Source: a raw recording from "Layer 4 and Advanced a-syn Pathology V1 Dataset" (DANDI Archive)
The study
Alpha-synuclein preformed fibrils, which seed Lewy-like aggregates, were injected into mouse primary visual cortex (V1), and neuronal calcium was imaged there in vivo: in Scnn1a-Cre:GCaMP8s mice at 3-6 months after injection and in Thy1-jRGECO1a mice at a later stage.

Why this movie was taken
It is one recording of many, not chosen for what it shows, from a spontaneous activity run in live mouse 1155, 5 months after injection. The file does not say whether this mouse got fibrils or was a control. Two-photon imaging of GCaMP8s, targeted mainly to layer 4 excitatory neurons; it brightens when they fire and does not label aggregates. Left: fluorescence, fixed contrast. Right: same field, dF/F against each pixel's 30th percentile in this clip, black 0% to white +99%; fine speckle is noise and embossed edges are tissue motion. The clip is an excerpt (raw frames 716-1315 of 3000, 10 Hz), four raw frames averaged per movie frame (0.4 s), 0-59.6 s, 150 frames, rigidly aligned, smoothed and downsized, so fast events are blurred. Spatial scale unknown; view may be rotated or mirrored.

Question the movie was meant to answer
Which labelled cells change in brightness during a spontaneous run, when, and how are these changes distributed across the field and over time?

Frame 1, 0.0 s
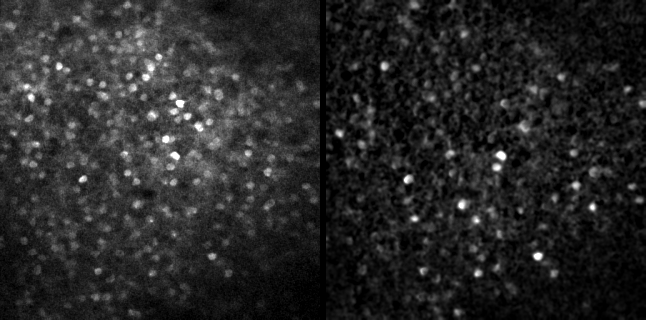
These are excitatory neurons of mouse primary visual cortex, mostly layer 4 cells, which normally receive visual drive from the thalamus and pass it on to other cortical layers, while exciting one another and being restrained by unlabelled inhibitory cells. When a neuron fires, calcium enters through voltage-gated channels and GCaMP8s brightens; as calcium is pumped out and the sensor releases it, the signal falls. The recording asks how spontaneous firing is shared among the cells. Alpha-synuclein aggregates could disturb synapses or excitability, but they are unlabelled and this animal's treatment is unknown, so nothing here can be attributed to pathology.

At this moment activity is sparse and scattered: perhaps a couple of dozen somata stand clearly above their own low-fluorescence level, among hundreds of labelled cells that are near it. Two adjacent neurons near the centre are elevated together, though one frame cannot show whether they are coupled. Several of the brightest somata in the fluorescence view barely register in dF/F, so their brightness probably reflects more sensor, higher resting calcium or steady firing rather than a new event. The elevated cells may already be decaying from earlier spikes. Faint crescents on some somata are better read as tissue motion.

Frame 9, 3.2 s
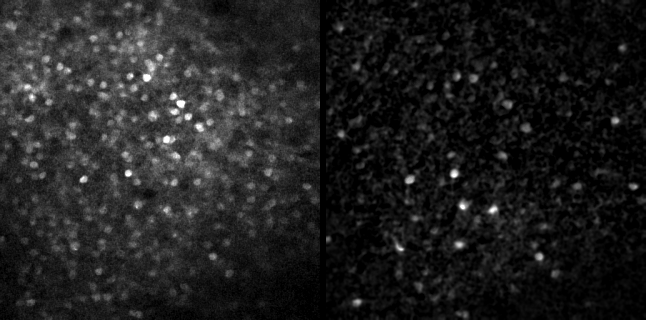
Activity passes from the neurons that were high at the start to others, while the population as a whole stays sparse. The central pair holds its signal at 0.4 s, then both cells decline by 3.2 s, one to faint and the other to about two fifths of its peak. This fits calcium clearance after earlier spiking, but parallel decay does not show that they drive each other. A neuron beside them climbs by 1.2 s and stays high for about two seconds. Single-spike GCaMP8s signals usually fade faster than that, so it probably fired a burst or kept firing. The neuron left of centre stays high throughout, probably for the same reason. One at the lateral edge jumps at 1.2 s and then decays.

At 2.8 s about six neurons scattered across the field brighten within one 0.4 s step, among them one below the pair that had fired at the start and dimmed. Chance or brief shared input could align so few cells. The other onsets are staggered, which argues against a field-wide synchronous event.

Around 1.2 s a diffuse signal lifts over a patch of the upper centre while the lower field dims, then subsides. It could be weak shared input reaching dendrites and axons in the neuropil, though out-of-focus cells could look alike.

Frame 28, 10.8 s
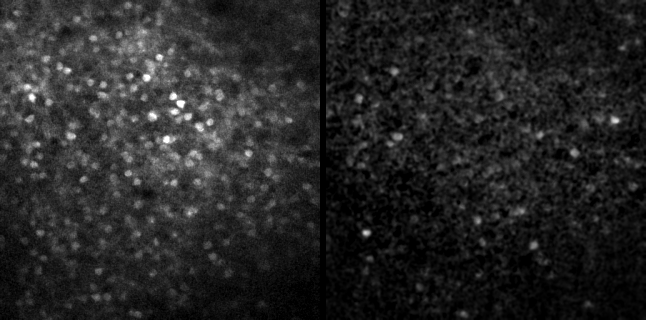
The active set keeps turning over, and a local central group briefly joins in before quieting. By 4.4 to 5.6 s several central neurons rise, including one of the original central pair firing again, while the leaders of 3.2 s fade; by 7.2 s most of this group has itself dimmed. The clustering is consistent with brief shared excitation, but the unequal peaks argue against a tight synchronous burst. The neuron left of centre, high since the start, climbs further to a peak at 4.4 s and then decays to near its reference level by 8.0 s, ending a bout of more than six seconds that probably needed repeated firing.

At 7.2 s the low lateral neuron jumps from near baseline and then holds, as a neuron in the lower field turns on beside one that had been active until about 6 s. This succession alone does not show a connection.

From 7.2 s the active somata are fewer and lie mostly in the flanks. The diffuse signal lifts weakly in the upper field at 9.6 s, then strengthens there and in the centre by 10.8 s, with few strong somata. The fine pattern of cells is unchanged, so a focus shift is unlikely. The uneven extent, strongest in the centre, favours weak, distributed neuropil activity over a uniform gain change.

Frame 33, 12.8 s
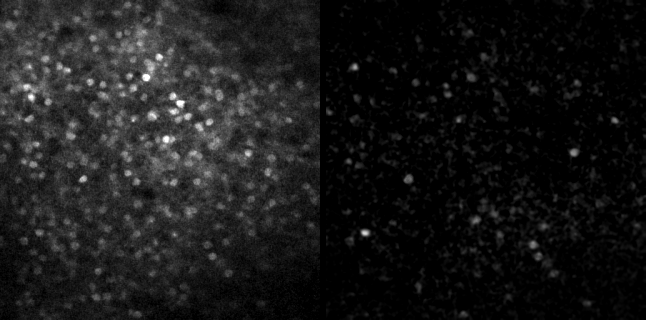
The neurons keep firing in a staggered sequence, and one fires again before its earlier calcium has cleared. The low lateral neuron falls to about 38% at 11.2 to 11.6 s, rises sharply at 12.0 s and stays high, probably from renewed spiking. The lateral neuron active at 10.8 s peaks at 11.2 s and is nearly gone by 12.8 s, one above it peaks at 11.6 s, and the neuron left of centre begins to recover at 12.0 s after its silence. A central neuron that fired earlier brightens again modestly around 11.6 to 12.0 s. A few lower-field cells remain elevated together at 12.8 s, but they had been so since earlier, at unequal onsets, so this shows no propagation.

The diffuse signal fluctuates, with a local patch at 12.0 s, then drops between 12.4 and 12.8 s: almost every region and most somata lose close to a tenth of their brightness, while a few strong somata stay high. The fine pattern of cells is unchanged across the step, and refocusing should have dimmed some cells and revealed others, so a focus shift is unlikely. A field-wide fall in neuropil activity or a common brightness change fits better. Strong somatic firing is partly separable from it.

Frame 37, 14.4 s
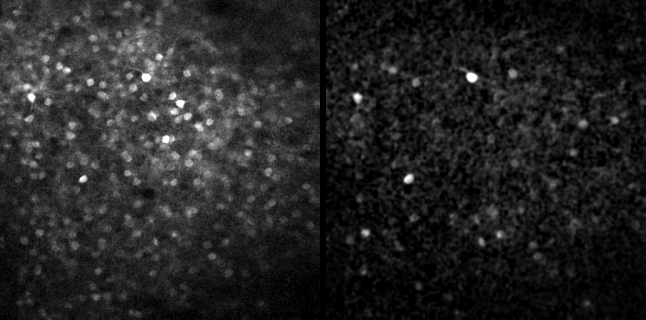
Strong firing is now concentrated in a few neurons that build up on different schedules. The neuron left of centre jumps at 13.2 s and stays high through 14.4 s, whereas one near the lateral edge climbs stepwise over the same period. Continued spiking probably adds calcium faster than it is cleared. An upper central neuron stays modestly elevated, then rises abruptly at 14.4 s, probably in a burst. It was already among the brightest somata, so its high resting fluorescence had not used up the sensor's range.

A thin process beside that soma brightens too, probably its dendrite, where back-propagating spikes can open calcium channels. The rise is weak, though, and the surroundings brighten in the same step. The low lateral neuron holds a steady, submaximal signal, and two lower somata brighten by 14.4 s.

The diffuse signal lifts by about a tenth in most regions at 14.4 s without changing the fine pattern of cells. Shared neuropil input or a common brightness change therefore explains it better than a focus shift. Since the other two strong neurons rose earlier, it cannot account for their onsets.

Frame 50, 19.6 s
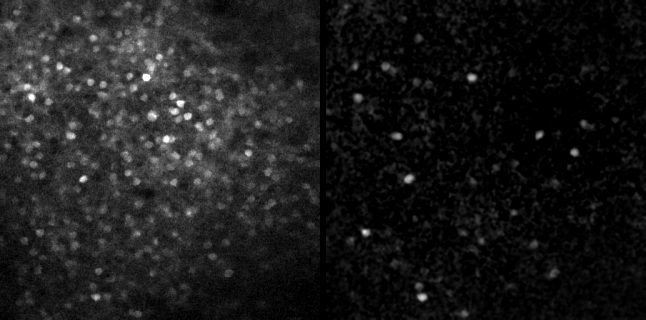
The upper central neuron sustains its bout, staying at the display ceiling until about 18.0 s and then declining through 19.6 s. Repeated spiking probably kept calcium high until firing slowed. Its thin process is visible to 16.0 s but lost by 16.8 s, while the soma is still bright. Thin dendrites may clear calcium faster, but the ceiling hides any early fall in the soma, so the two cannot be compared here.

Other neurons fire in overlapping turns: a central cell climbs from 15.2 s to the ceiling at 16.0 to 16.8 s and is nearly gone by 18.8 s, with weaker neighbours elevated at 16.8 s. One toward the flank peaks at 15.2 to 16.0 s, and another below it at 18.0 s. Two low-field neurons rise by 16.0 s; the nearer to the margin holds through 18.8 s, while the other fades from 17.6 s. The neuron left of centre remains elevated at each sampled moment.

The diffuse signal concentrates in the upper field at 15.2 s, is broad at 17.2 to 18.0 s, then subsides over about 1.6 s to 19.6 s. The gradual fall, with the fine pattern of cells preserved, fits quieter neuropil or a common dimming better than a focus shift; several somata dim with it.

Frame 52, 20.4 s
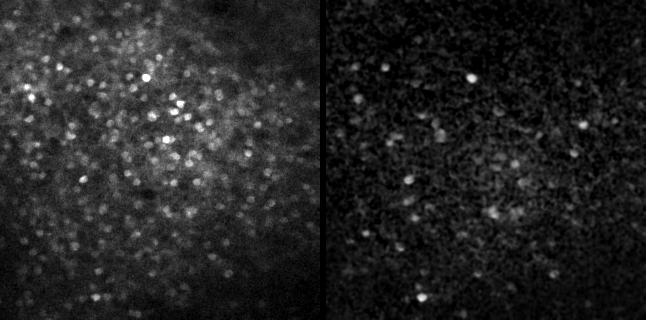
A local group of neurons below the centre joins in while several earlier bouts end. One soma there brightens at 20.0 s within a patch of raised diffuse signal that reaches up toward the centre. By 20.4 s a few weak central somata stand out above it. Brief shared excitation reaching dendrites and cell bodies together could produce this, with only some cells firing.

The upper central neuron, which had been declining, climbs again across both steps, so it probably resumed spiking before its calcium had cleared. A flank neuron also rises stepwise, while the cell just central to it fades and the low lateral neuron dims. The neuron left of centre and the low-field neuron stay elevated.

These opposing changes cannot come from a uniform gain change. New crescents on several somata indicate a slight sideways movement of the tissue. The weakest rises, and the dimming and blurring of one soma above the neuron left of centre, may partly reflect it, but the same cells remain in view, so a focus change is not needed.

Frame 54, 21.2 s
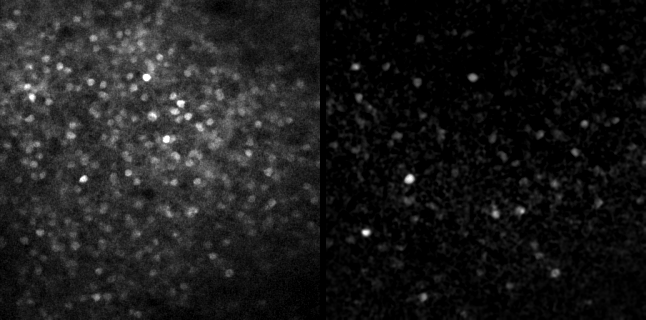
Two neurons fire strongly while the surrounding activity quiets. The low lateral neuron, which had dimmed to about half its display range by 20.4 s, jumps by 20.8 s and remains high at 21.2 s, probably in a renewed burst that began before its calcium had cleared. The neuron left of centre, already elevated, steps up over the same interval, so it probably added spikes faster than it could remove calcium. The shared timing could reflect common input, but one coincidence in 0.4 s averages does not show it.

The upper central neuron's second rise proves short. It fades along with the flank neuron, while the low-field neuron drops sharply, ending its long bout.

The diffuse signal below the centre is largely gone by 21.2 s, and the weak central somata fade with it, but two nearby somata persist as compact spots, one sharpening at 20.8 s. That supports firing in these two cells beyond the local neuropil signal; the weaker ones may have been mainly neuropil or movement.

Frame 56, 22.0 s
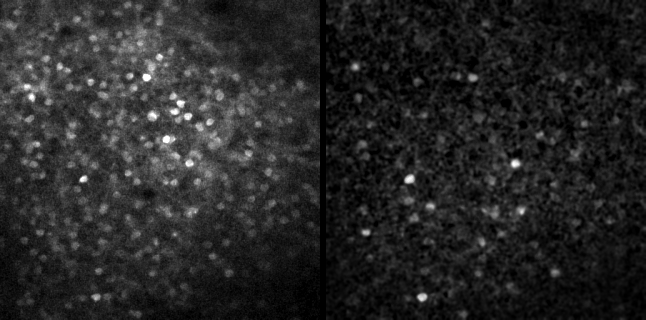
A neuron just below the centre becomes one of the strongest responders again. It is the central cell that fired at 16.0 to 16.8 s, and after a small rise at 20.4 s it falls back by 21.2 s, jumps by 21.6 s and is still high at 22.0 s, probably in a new burst. The low-field neuron near the lower margin, whose long bout had just lapsed, climbs over both steps, consistent with resumed spiking. The low lateral neuron does the opposite, declining steadily to about 60% by 22.0 s, as slower firing and calcium clearance would produce. The neuron left of centre stays high, which suggests continued spiking.

The diffuse signal lifts across most of the field over both steps. This could be shared input to the neuropil or a common brightness change, but the low lateral neuron dims against it, so general dimming does not explain that decline. Of the two persistent somata below the centre, one fades into a diffuse patch, while the other dims slightly and recovers, perhaps with a few new spikes. Weak new spots are uncertain against the raised background.

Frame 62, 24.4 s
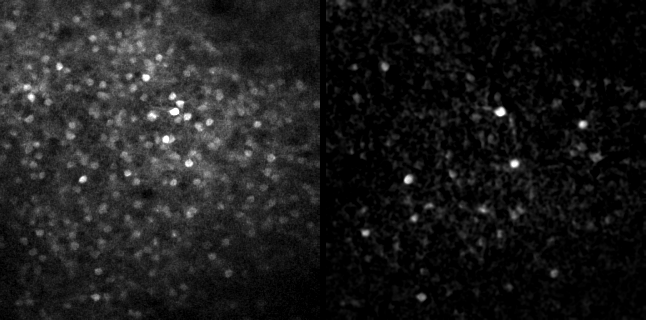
A few neurons keep firing strongly while the surrounding diffuse signal surges and then recedes. That signal lifts around the centre and one flank at 22.4 to 22.8 s, and a flank neuron jumps at 22.4 s and holds through 24.4 s, probably by repeated spiking. A neuron in the bright central cluster also jumps at 22.4 s, with a thin process, probably a dendrite. The process is lost by 23.2 s while the soma stays bright. A small soma below the neuron left of centre jumps at 22.8 s and fades by 24.4 s, and weaker central neighbours appear briefly near 23.6 s.

At 24.4 s the clustered neuron jumps to the display ceiling and its process reappears, consistent with a new burst invading the dendrite, as the neuron below centre, which had been declining, recovers. Both rise against the lowest background of the interval, so neither the events nor the process is likely to be neuropil spillover. Common input could explain the coincidence. The low-field neuron near the lower margin decays after 22.8 s as its firing presumably slows.

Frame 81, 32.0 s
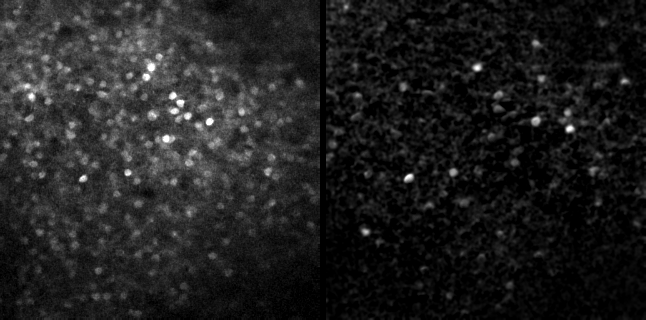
The population passes from strong, sparse firing into a lull, then a different set of neurons takes over. At 24.8 s five neurons brighten within one 0.4 s step, two of them to near the display ceiling: one between the neuron left of centre and the one below centre, and one in the flank. This is more alignment than independent timing would usually give, so brief shared input is plausible, though tissue movement is also greater here. The clustered central neuron stays high while the neuron below centre fades. By 27.6 to 28.0 s nearly every soma is dim, including the neuron left of centre, which resumes at 28.4 s and peaks at 29.2 s.

At 29.2 to 29.6 s the diffuse signal returns in the upper field only, along with an upper central neuron and one in the flank. Diffuse signal and somata drop at 30.0 to 30.8 s, then recover by 32.0 s, with the neuron left of centre active again. The fine pattern of cells is largely preserved, so reduced activity or a common dimming fits these troughs better than a focus shift; motion edges at 32.0 s reflect slight sideways movement. Local firing is clearer in two adjacent flank neurons: one leads at 29.6 s and is weaker by 32.0 s, when its neighbour dominates, which a common brightness change cannot explain.

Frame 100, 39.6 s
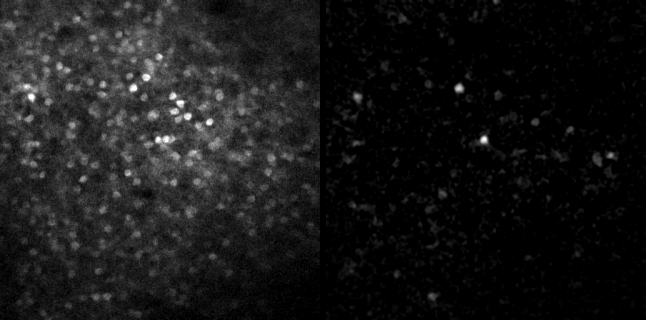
The population returns to very sparse firing after one tightly local event. The upper central neuron active at 32.0 s fades by 34.0 s, while the dominant flank neuron holds through 35.6 s and then declines, probably as its firing tapers. The low lateral neuron rises again at 34.4 s, and the neuron left of centre recovers before going quiet by 36.0 s.

At 34.8 s three neighbouring neurons at the upper margin jump together from near baseline to above 90%, and a neuron in the lateral field peaks in the same step as the diffuse signal crests. The margin trio then decays over several seconds. Shared input to a small group is the simplest reading. The tissue also changes slightly at 34 to 36 s, which may have improved the view of these cells, but it then holds nearly steady while they fade, as calcium clearance would predict. The diffuse signal collapses by 36.0 s, lingering longest in one upper flank.

An upper central neuron jumps to near the display ceiling at 36.4 s, holds until 38.0 s and then decays, consistent with a burst followed by clearance. A second, beside a steadily bright soma, lights at 38.0 s and is near the ceiling by 38.8 s, showing a faint process, probably a dendrite, by 39.6 s. Their order alone does not show transmission.

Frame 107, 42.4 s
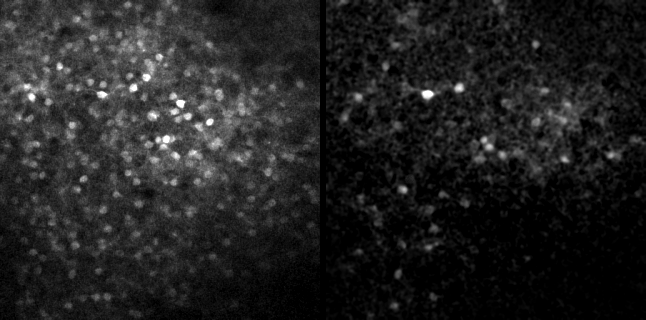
Firing broadens from one dominant neuron into a local group, then shifts to another strong responder. The central neuron beside the steadily bright soma peaks at 40.0 s and then declines, probably as its burst ends and calcium clears. As it fades, two close neighbours are elevated by 41.6 s and a weaker one beyond them by 42.0 s. Recurrent excitation or shared input could recruit such a cluster, but this order does not show spread between them, and the fading soma's narrowed outline at 40.4 to 40.8 s suggests movement that could affect weak signals.

The upper central neuron decays to 40.8 s, then is bright again by 41.6 s, probably from renewed spiking. A neuron beside it, faint at 41.6 s, rises at 42.0 s and reaches the display ceiling at 42.4 s with a thin process, probably a dendrite carrying calcium from the same burst.

The diffuse signal returns in the upper field and strengthens in one flank by 42.4 s, while much of the lower field stays dark. Regional neuropil input or a tilt in focus fits this better than a uniform gain change.

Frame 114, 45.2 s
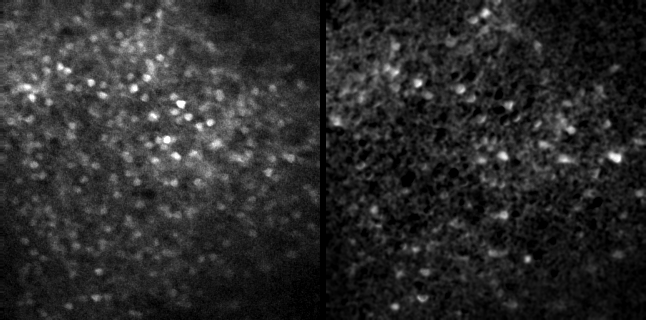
Firing in the upper field passes to new neurons before a broad surge. The neuron with the thin process stays at the display ceiling through 43.2 s, is much dimmer by 44.0 s, partly rebounds and is weak against its surroundings by 45.2 s, probably because its burst ended and calcium was cleared. Its process falls first, with about half its rise left by 44.0 s when the soma keeps about two thirds, consistent with somewhat faster clearance in a thin dendrite. Its active neighbour declines later, while two other nearby neurons appear by 44.0 s: one dims by 44.8 s, the other holds. Staggered shared input could recruit them, but transmission between them is not shown.

A neuron in the opposite flank strengthens by 43.2 s and remains bright, probably through repeated spiking, as the central cluster's first pair fades.

At 45.2 s diffuse signal surges in one upper flank. In the same step two of the three upper-margin neurons that fired together at 34.8 s jump again, and the third rises less. This repeat, again with a diffuse surge, suggests a group recruited by shared input. Smeared edges show the tissue shifting slightly, perhaps because the mouse moved, so weak new spots and losses here are unreliable, but an arousal-related rise in neuropil activity could coincide with the movement.

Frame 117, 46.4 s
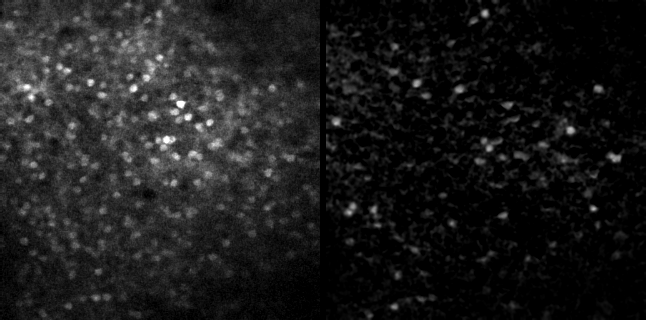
A small set of neurons outlasts the broad rise in signal, which recedes from 45.6 s and collapses across most of the field by 46.4 s. Two upper-field somata stay bright at every step, one of them an upper-margin neuron that peaks at 45.6 s and then decays, and a flank neuron strengthens to 46.0 s, so these cells probably kept calcium raised by continued spiking or were still clearing it.

Other cells change at different times. A neighbouring pair in the lower lateral field turns on at 45.6 s and holds, and another flank neuron emerges by 46.0 s. The brightest flank neuron stays strong through 46.0 s, then dims. In the central group, one soma drops sharply at 46.4 s while a close neighbour holds, which a common brightness change alone cannot explain.

The tissue has not fully settled: somata still look flattened or wedge-shaped. The collapse itself, however, dims most regions and most somata alike and leaves the fine pattern of cells nearly unchanged, so an abrupt focus shift is unlikely. Neuropil quieting after a movement-related arousal, or a common dimming of the tissue, could produce it and exaggerate these decays.

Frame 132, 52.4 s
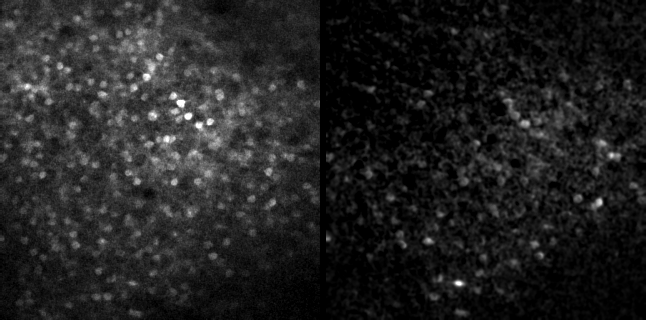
Activity thins almost to silence, then a new set of neurons fires before the diffuse signal returns. By 47.2 s most survivors of the earlier collapse are barely visible, although a few upper-field and flank somata partly recover at 48.4 s. The upper central neuron that burst at 36.4 s fires again at 48.8 to 49.2 s, among the strongest signals of this lull, and fades by 50.8 s. By 49.6 s rounder outlines suggest that the tissue has settled, making the new responders more credible. A central neuron climbs from 49.6 s to a peak at 50.4 s and is nearly gone by 51.2 s, consistent with a short burst. A neighbour appears at 50.0 to 50.4 s and another, lying between them, at 52.4 s; this local turnover fits staggered shared input but does not show transmission.

A lower-flank neuron, by contrast, turns on at 47.6 s and, apart from a dip at 48.4 s, stays elevated to 52.4 s, even through the broad trough at 51.2 s, probably by repeated spiking. A flattened spot near the lower margin also persists from 49.6 s and strengthens, but may be a cell only partly in focus.

At 52.4 s diffuse signal fills the centre and one flank but few somata are strong, suggesting regional neuropil input.

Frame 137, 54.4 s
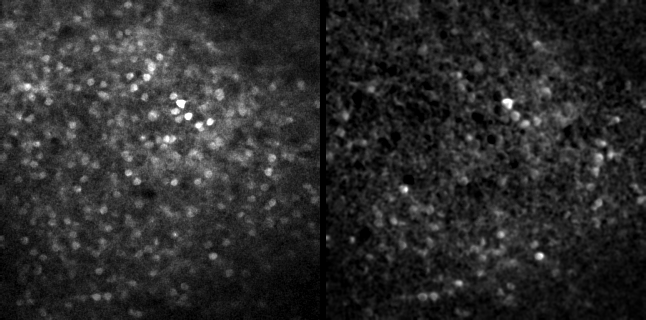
Firing continues as local turnover in the central cluster and one flank, before a broad signal returns at 54.4 s. The steadily bright central neuron climbs from 52.8 s to become the strongest there by 54.4 s, probably as repeated spikes add calcium faster than it is cleared. The neuron at the other end of this row peaks at 53.2 to 53.6 s and fades, while one between them holds. Their different courses show separable activity, not transmission.

In the flank, one neuron dims as a close neighbour rises at 53.2 s and stays elevated. The long-active lower-flank neuron slowly declines by 54.4 s, against the rising background, suggesting its firing has slowed. The flattened spot near the lower margin also dims.

The diffuse signal is low at 53.6 s, then lifts across most of the field with the fine pattern of cells unchanged, which favours neuropil input or a common brightening over a focus shift. Soma-sized dark holes are neurons that stay below their own reference level while their surroundings brighten; one is the now silent neuron left of centre, whose reference was raised by its long bouts. A lower-lateral soma bordering it lights at 54.0 s, before the broad lift, so it probably fired. The low-field neuron near the margin and its neighbour also appear, beside a thin process.

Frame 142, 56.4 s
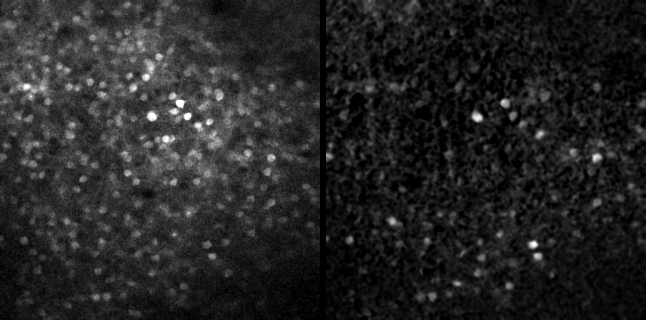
The diffuse signal recedes from 55.2 s while a few neurons keep firing or start, so activity is sparse again. The strongest central neuron stays bright through 56.0 s and then dims, probably as its burst slows. Its neighbours along the row follow different courses: the nearest peaks at 54.8 s, the next briefly strengthens at 55.6 s, and one beyond emerges at 55.2 s and holds. These unequal timings do not establish transmission down the row.

A nearby soma, a silent dark hole at 54.4 to 55.2 s, climbs stepwise from 55.6 s and is strong at 56.4 s. It rises as the background falls and the fine pattern of cells holds, so it probably began firing and then burst. A lower-field neuron likewise climbs from 55.2 s as its bright neighbour dims, and a flank neuron strengthens by 56.4 s.

The lower-lateral soma beside a hole peaks at 54.4 to 54.8 s and is nearly gone by 55.6 s, a course that fits a short burst and calcium clearance. The marginal pair, which includes the low-field neuron active earlier, peaks at 54.8 s and fades more slowly than the broad signal, so real firing there is plausible.

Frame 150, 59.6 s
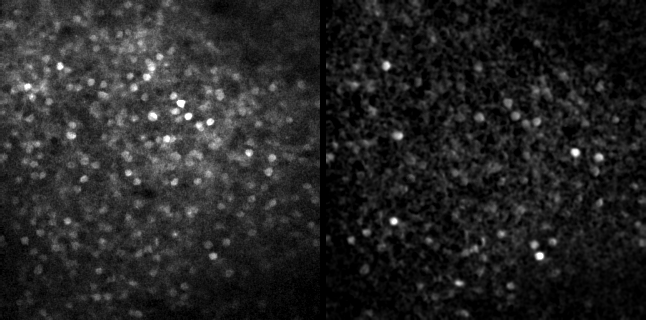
Dominance shifts between close neighbours in two places as the clip ends, and activity stays sparse. In the flank, one neuron is at the display ceiling by 57.6 s and from 58.4 s falls to about two thirds of it, while its neighbour rises at 58.4 s and is at the ceiling by 59.2 s. In the lower-field pair, the cell that led at 56.4 s weakens with a brief rebound near 58.0 s, as the other climbs by 57.6 s and holds. One burst probably slows as another begins. These opposing courses argue against a common gain change, but do not show transmission.

A second lower-lateral neuron, a little above and central to the low lateral neuron followed earlier, is near the ceiling by 57.6 s and holds to the end, probably through repeated spiking; the original one recovers only modestly from 58.8 s. A neuron at the field's edge jumps to the ceiling at 56.8 s and stays high through 58.0 s. In the opposite flank, one neuron appears at 58.4 s and another strengthens from 58.8 to 59.6 s. The central neuron that jumped at 56.4 s is dim by 57.6 s and only partly recovers, fitting a brief burst.

Diffuse signal rises modestly in the upper field around 57.6 to 58.4 s, then recedes while the strong somata persist, so neuropil spillover cannot explain them.

